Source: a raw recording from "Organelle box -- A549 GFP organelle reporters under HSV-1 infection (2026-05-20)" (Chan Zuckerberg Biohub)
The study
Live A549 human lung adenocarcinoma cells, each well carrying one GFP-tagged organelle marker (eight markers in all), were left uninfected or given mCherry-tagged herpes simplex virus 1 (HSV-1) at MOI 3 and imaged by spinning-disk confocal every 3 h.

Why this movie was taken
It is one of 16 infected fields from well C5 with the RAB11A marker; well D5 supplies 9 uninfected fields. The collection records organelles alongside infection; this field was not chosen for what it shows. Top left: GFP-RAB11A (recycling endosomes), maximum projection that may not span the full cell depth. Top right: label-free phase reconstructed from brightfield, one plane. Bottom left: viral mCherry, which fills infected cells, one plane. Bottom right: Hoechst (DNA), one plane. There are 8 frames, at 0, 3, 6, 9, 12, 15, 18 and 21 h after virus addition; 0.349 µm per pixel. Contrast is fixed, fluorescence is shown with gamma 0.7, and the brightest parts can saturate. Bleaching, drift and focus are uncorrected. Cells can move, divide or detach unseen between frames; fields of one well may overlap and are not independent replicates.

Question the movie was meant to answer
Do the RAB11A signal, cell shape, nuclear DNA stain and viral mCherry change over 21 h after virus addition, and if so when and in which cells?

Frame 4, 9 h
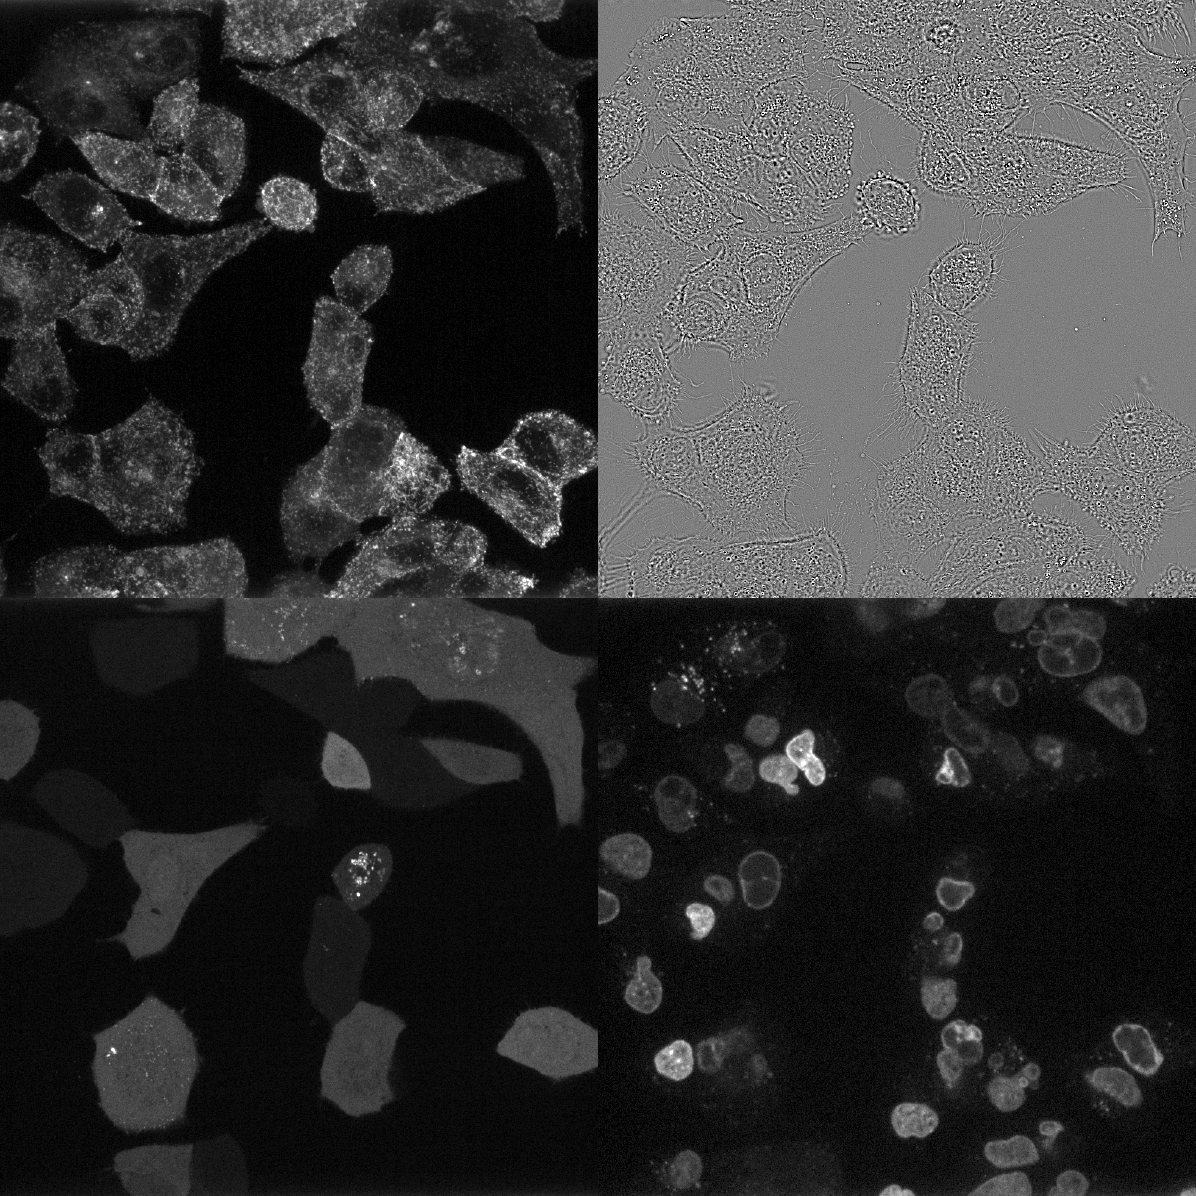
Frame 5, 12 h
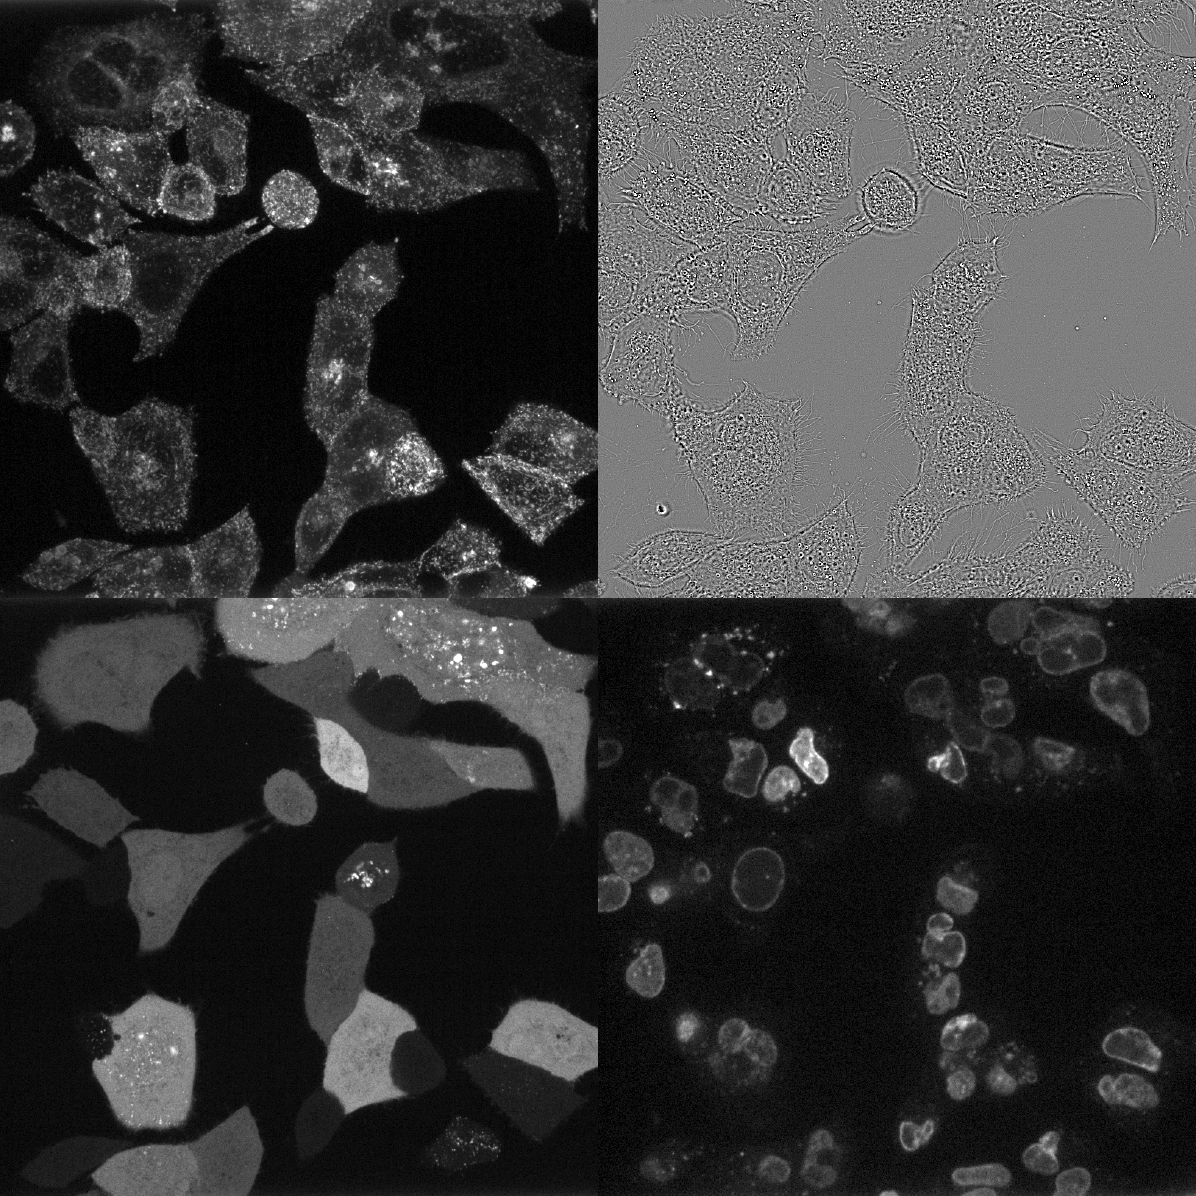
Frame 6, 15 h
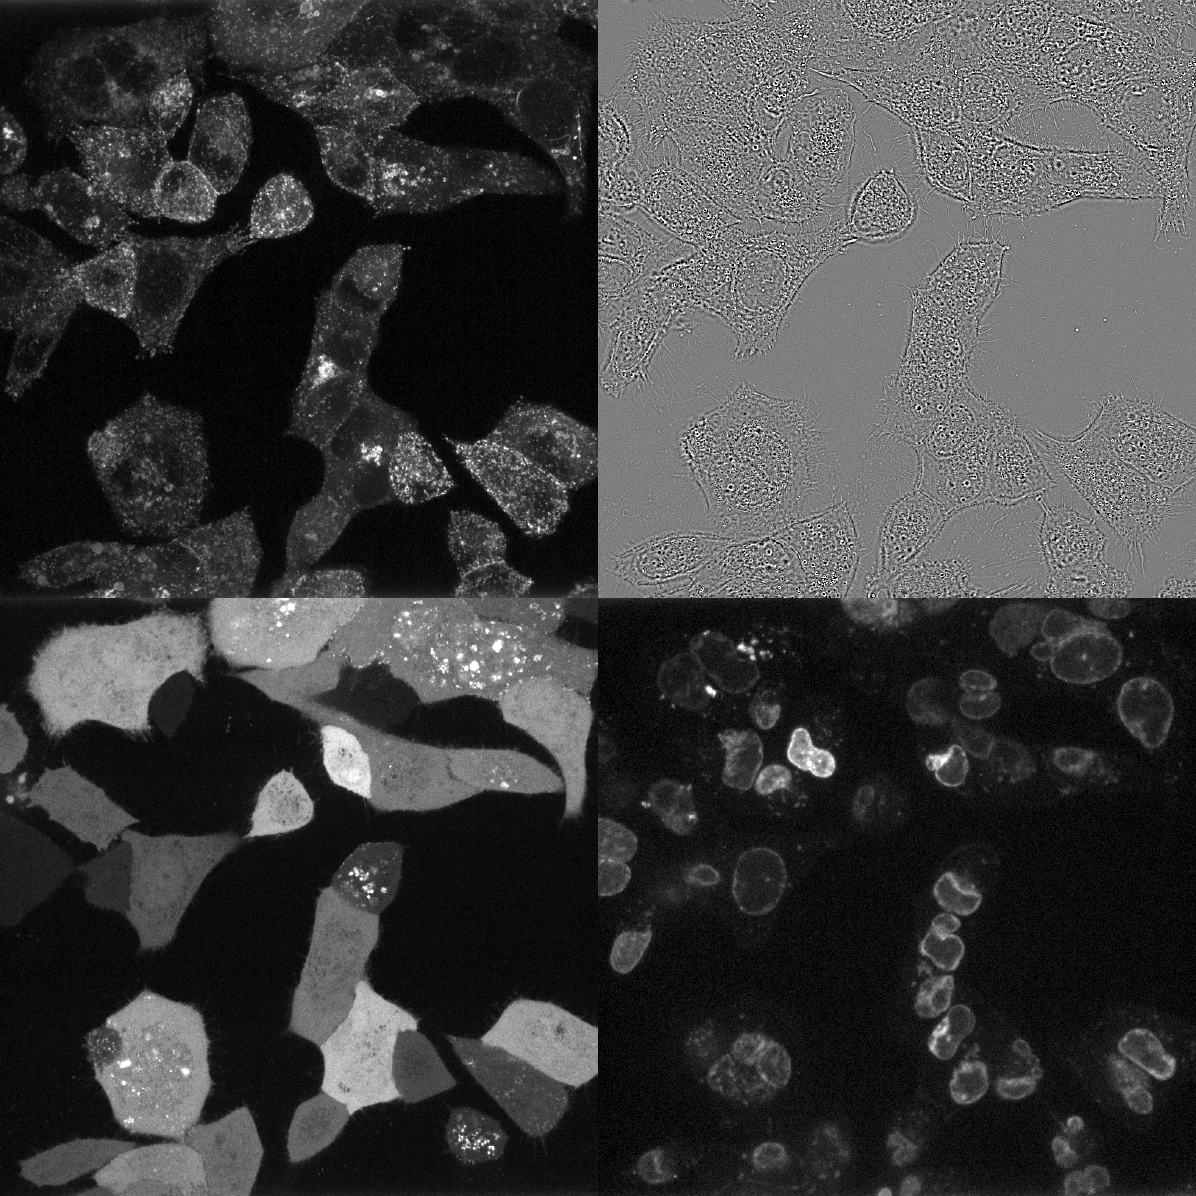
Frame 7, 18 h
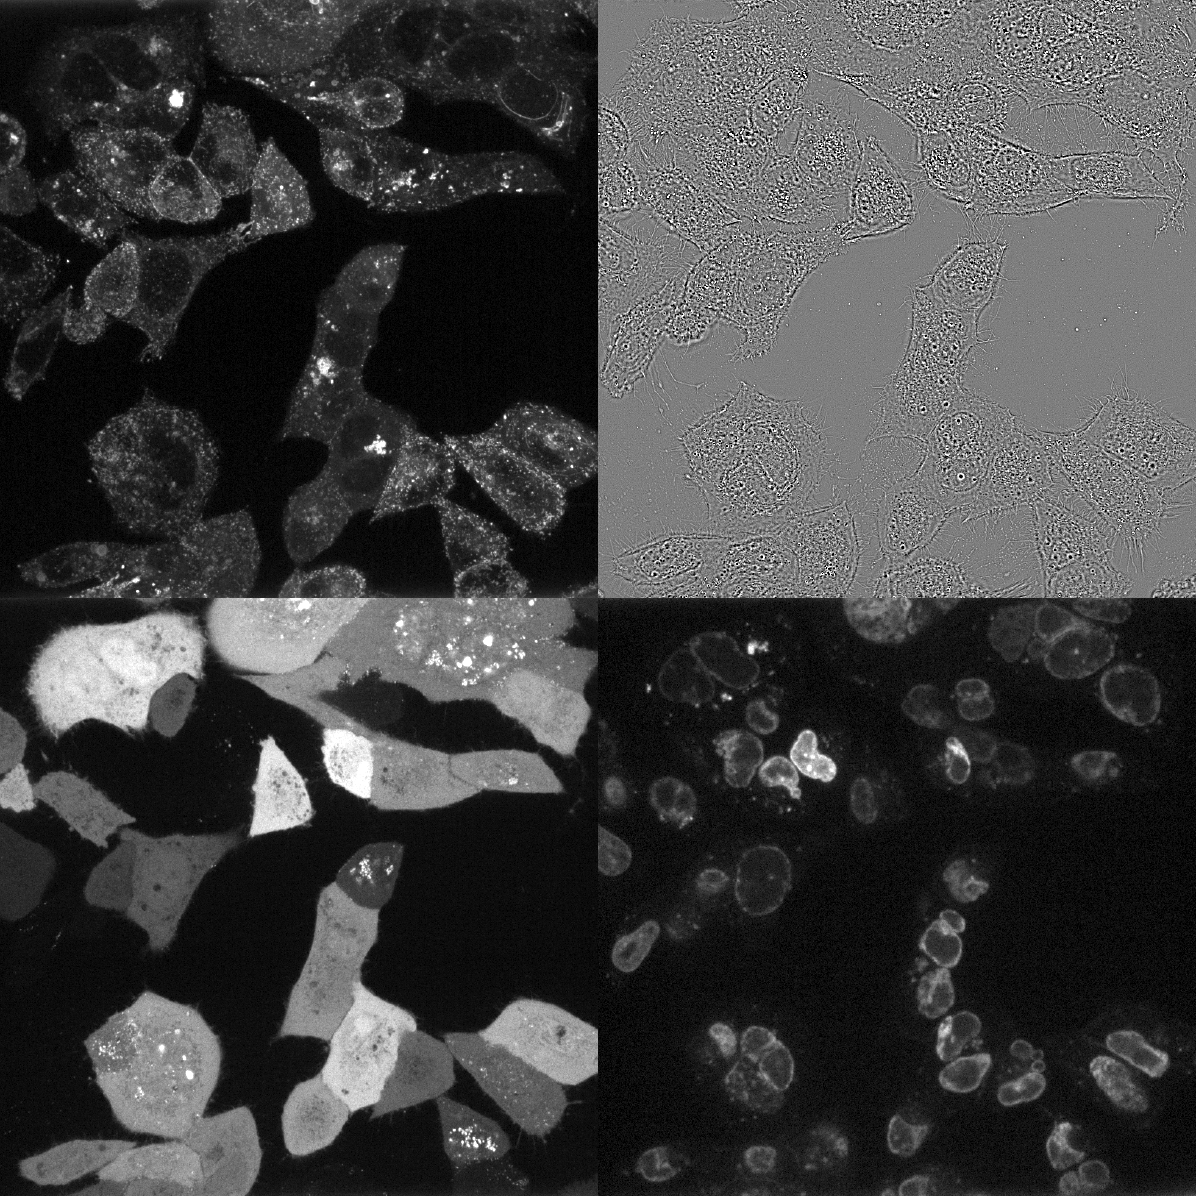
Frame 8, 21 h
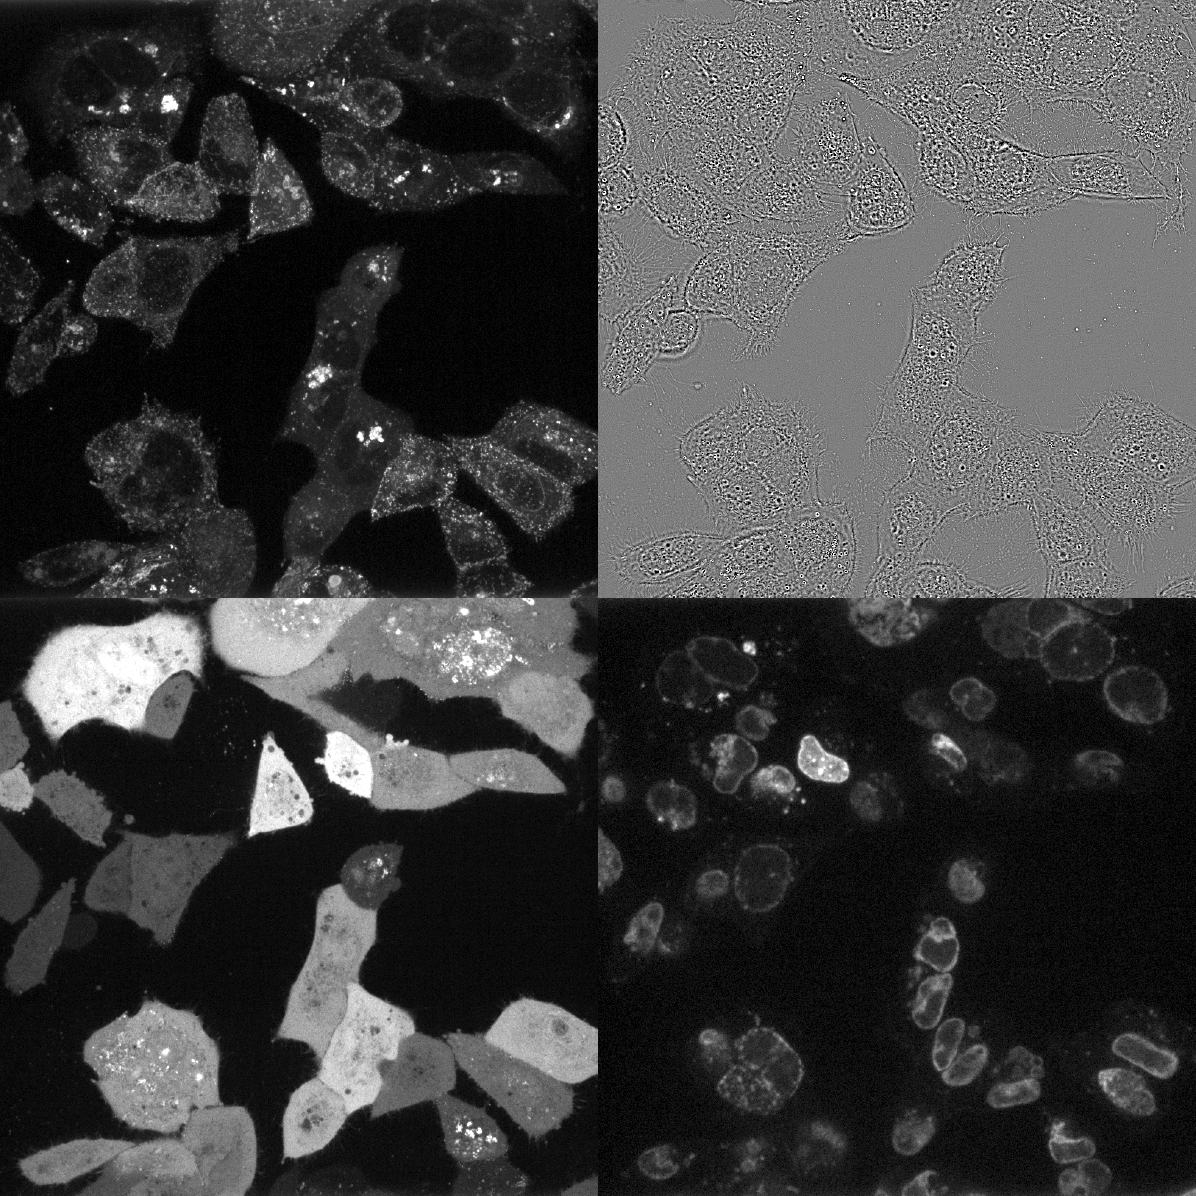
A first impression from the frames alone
Recycling endosomes condense into large compact juxtanuclear bodies while scattered puncta thin, out of step with viral reporter level. Frames: scattered RAB11A puncta give way to a few very bright bodies beside Hoechst-rimmed nuclei. The notch cell forms an intense body at 18 h while its mCherry is far below its neighbour's, whereas the very bright re-spread triangular cell keeps dispersed RAB11A. Earlier notes report fewer scattered puncta in two clustering cells and no comparable increase in uninfected fields. Known: HSV-1 gets its final envelope from cytoplasmic membranes, and recycling endocytic membranes are implicated. Inference: endosomes may be gathered at an assembly compartment at a step not timed by the reporter, or the compartment may collapse as microtubule organisation fails. The decoupling suggests a separate switch in each cell, such as infection stage or centrosome state.

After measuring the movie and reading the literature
Recycling endosomes clump in some herpes-infected cells
In a minority of herpes-infected lung cells (dense clumps beside 14 of 161 detected nuclei at 21 h, against 0 of 179 in uninfected cells), scattered recycling endosomes gather into a dense clump near the nucleus, and neither the amount nor the start time of the virus signal alone predicts which cells do it.

Cells return membrane to their surface through RAB11A-marked recycling endosomes, and HSV-1 is thought to draw part of its envelope from such membranes. The first reader saw scattered RAB11A turn into compact bodies beside nuclei, out of step with the viral reporter.

What cannot be said comes first: no marker here shows virus assembly, lysosomes, Golgi or microtubules, so cause and mechanism are untested. There is one infected and one control well.

The bodies are real but belong to a minority. A strict detector finds compact bodies at 14 of 161 nuclei at 21 h in three infected fields (4/49, 2/47, 8/65) and at 0 of 179 in three uninfected fields, where it finds none at any frame. This is a lower limit; looser detectors also fire on bright edges in early and uninfected fields. In the elongated cell nothing large exists at 9 h, 40 µm² at 12 h and 53-56 µm² after; the bright and notch cells follow. Scattered puncta thin clearly in 5 of 7 tracked cells, partly through general dimming.

The claimed decoupling is half right. Its main example fails: the notch cell is dim because its reporter rose late, at about 15 h, just before its body. Yet reporter level does not predict body share (rho 0.10, n 60), and time since onset does not either: of 31 unselected infected tracks only 3 formed a body, 0, 3 and 9 h after onset, and 28 did not. Among 12 hand-tracked cells, mostly picked as formers, 5 of the 8 formers did so at 3 h; that is a description of chosen cells, not a rule. Something beyond the reporter selects the cells, and a switch is only one possibility.

Maximum projection can stack membranes and enlarge bodies in rounded cells, but bodies also form in flat ones. GFP level is weakly associated with share (rho 0.31). mCherry exclusion, expected of a membrane cluster, holds in all 7 large single bodies but only 25 of 39 overall. Small upper-left bodies lie on Hoechst clumps, so degradation stays open.

The best reading, by inference, is infection-linked gathering of recycling endosomes near the nucleus. The nearest paper opened, PMC7948757, already shows Rab4a and EEA1 endosomes and lysosomes gathering there in HSV-1-infected fibroblasts, then spreading. What is left is RAB11A, A549 cells, minority occurrence, and persistence to 21 h in 7 of 8 hand-tracked formers. Seven searches found no such film. Comparing LAMP1, EEA1, GOLGA2 and MAP4 wells would test the rivals.

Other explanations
1. Separate per-cell switch (first reader). For: 28 of 31 tracked infected nuclei form no compact body; delays 0-9 h; no relation to reporter level. Against: its headline notch example is explained by late onset. Not excluded as what selects the cells; no switch is seen. About 30%.
2. Passive collapse on microtubule or MTOC loss or retraction. MTOC loss is reported in HSV-1 (PMC7948757). Bodies form in spread cells too (elongated, C5_10 cell 4). Untested here; overlaps the best explanation as its mechanism, about 35%.
3. Degradative (lysosomal/autophagic) GFP clumps or dying cells. For: upper-left GFP spots lie on cytoplasmic Hoechst clumps; three C5_10 cells (2, 5, 22) with over 80% of GFP in one body are small or rounded with weak reporter (0.05-0.11). Against: little matching Hoechst at notch, elongated and bright bodies, but Hoechst is one plane. About 25%.
4. Projection or rounding. Maximum projection can pile membranes from different depths into one bright spot, and exaggerates it in thick cells. It could enlarge bodies in rounded cells; it does not readily make them in flat cells, and rounded triangle at 12 h and rounded uninfected cells lack them. About 5% as the whole explanation.
5. mCherry bleed-through. Bright mCherry cells are not GFP-bright. Under 2%.
6. GFP level. Mean GFP against share rho 0.31, p 0.016: a real association against us, though the mean includes the body; high-GFP triangle has none.
7. Well difference (one infected, one control well). Infected fields at 0-3 h show 0 compact bodies, which argues against a pre-existing difference; not excluded.

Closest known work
Nearest: PMC7948757 (opened). Same: HSV-1 staged per cell by reporter; Rab4a and EEA1 early endosomes and lysosomes move from scattered to a juxtanuclear glycoprotein-C-rich compartment; Golgi compaction, MTOC loss; the Fig. 3C caption describes Rab4a clustering then re-spreading. Differs: HFF cells, early endosomes. Left as new: RAB11A, A549, a minority of cells, and persistence to 21 h in 7 of the 8 hand-tracked formers (the '88' cluster shrinks from 44 to 18 µm²).
- PMC9262197 (opened at passages): more juxtanuclear vesicles in HSV-1-infected U2OS cells; vesicle type unidentified, no RAB11A.
- PMC8262985 (opened at passages): HSV-1 uses recycling endocytic membranes, with Rab11 important for envelopment; juxtanuclear membrane accumulations described after CHMP4C depletion, which is not the case here.
- PMC11265375 (opened at passages): HSV-1 forms one centrosomal assembly compartment in neuronal CAD cells; epithelial assembly described as dispersed.
- PMC8398575, PMC11853475 (search extract only): reorganised endosomal recycling compartment in murine cytomegalovirus; a different virus.

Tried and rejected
- Fixed and local thresholds on GFP did not cleanly separate early or uninfected fields; a compact-shape, near-nucleus test did.
- A fixed 3 h delay, stated in my first version from chosen cells, failed in unselected tracks: 3 formers at 0, 3, 9 h and 28 non-formers. Withdrawn. The tracker kept only nuclei followed over all of 9-21 h and lost the named main-field formers, so it is a small and imperfect sample.
- Body share against reporter level: none.
- mCherry exclusion as a general feature: 25 of 39, only 6 beyond chance; not claimed.
- Automatic cell segmentation split and merged cells; merged by hand.
- Fixed-disc track missed the small upper-left bodies; judged by eye.
- Not possible here: fifth-plus movies (C5_8), z-stacks, EEA1/LAMP1/GOLGA2/MAP4 wells, staining, drug tests. Hoechst-rim timing not quantified.

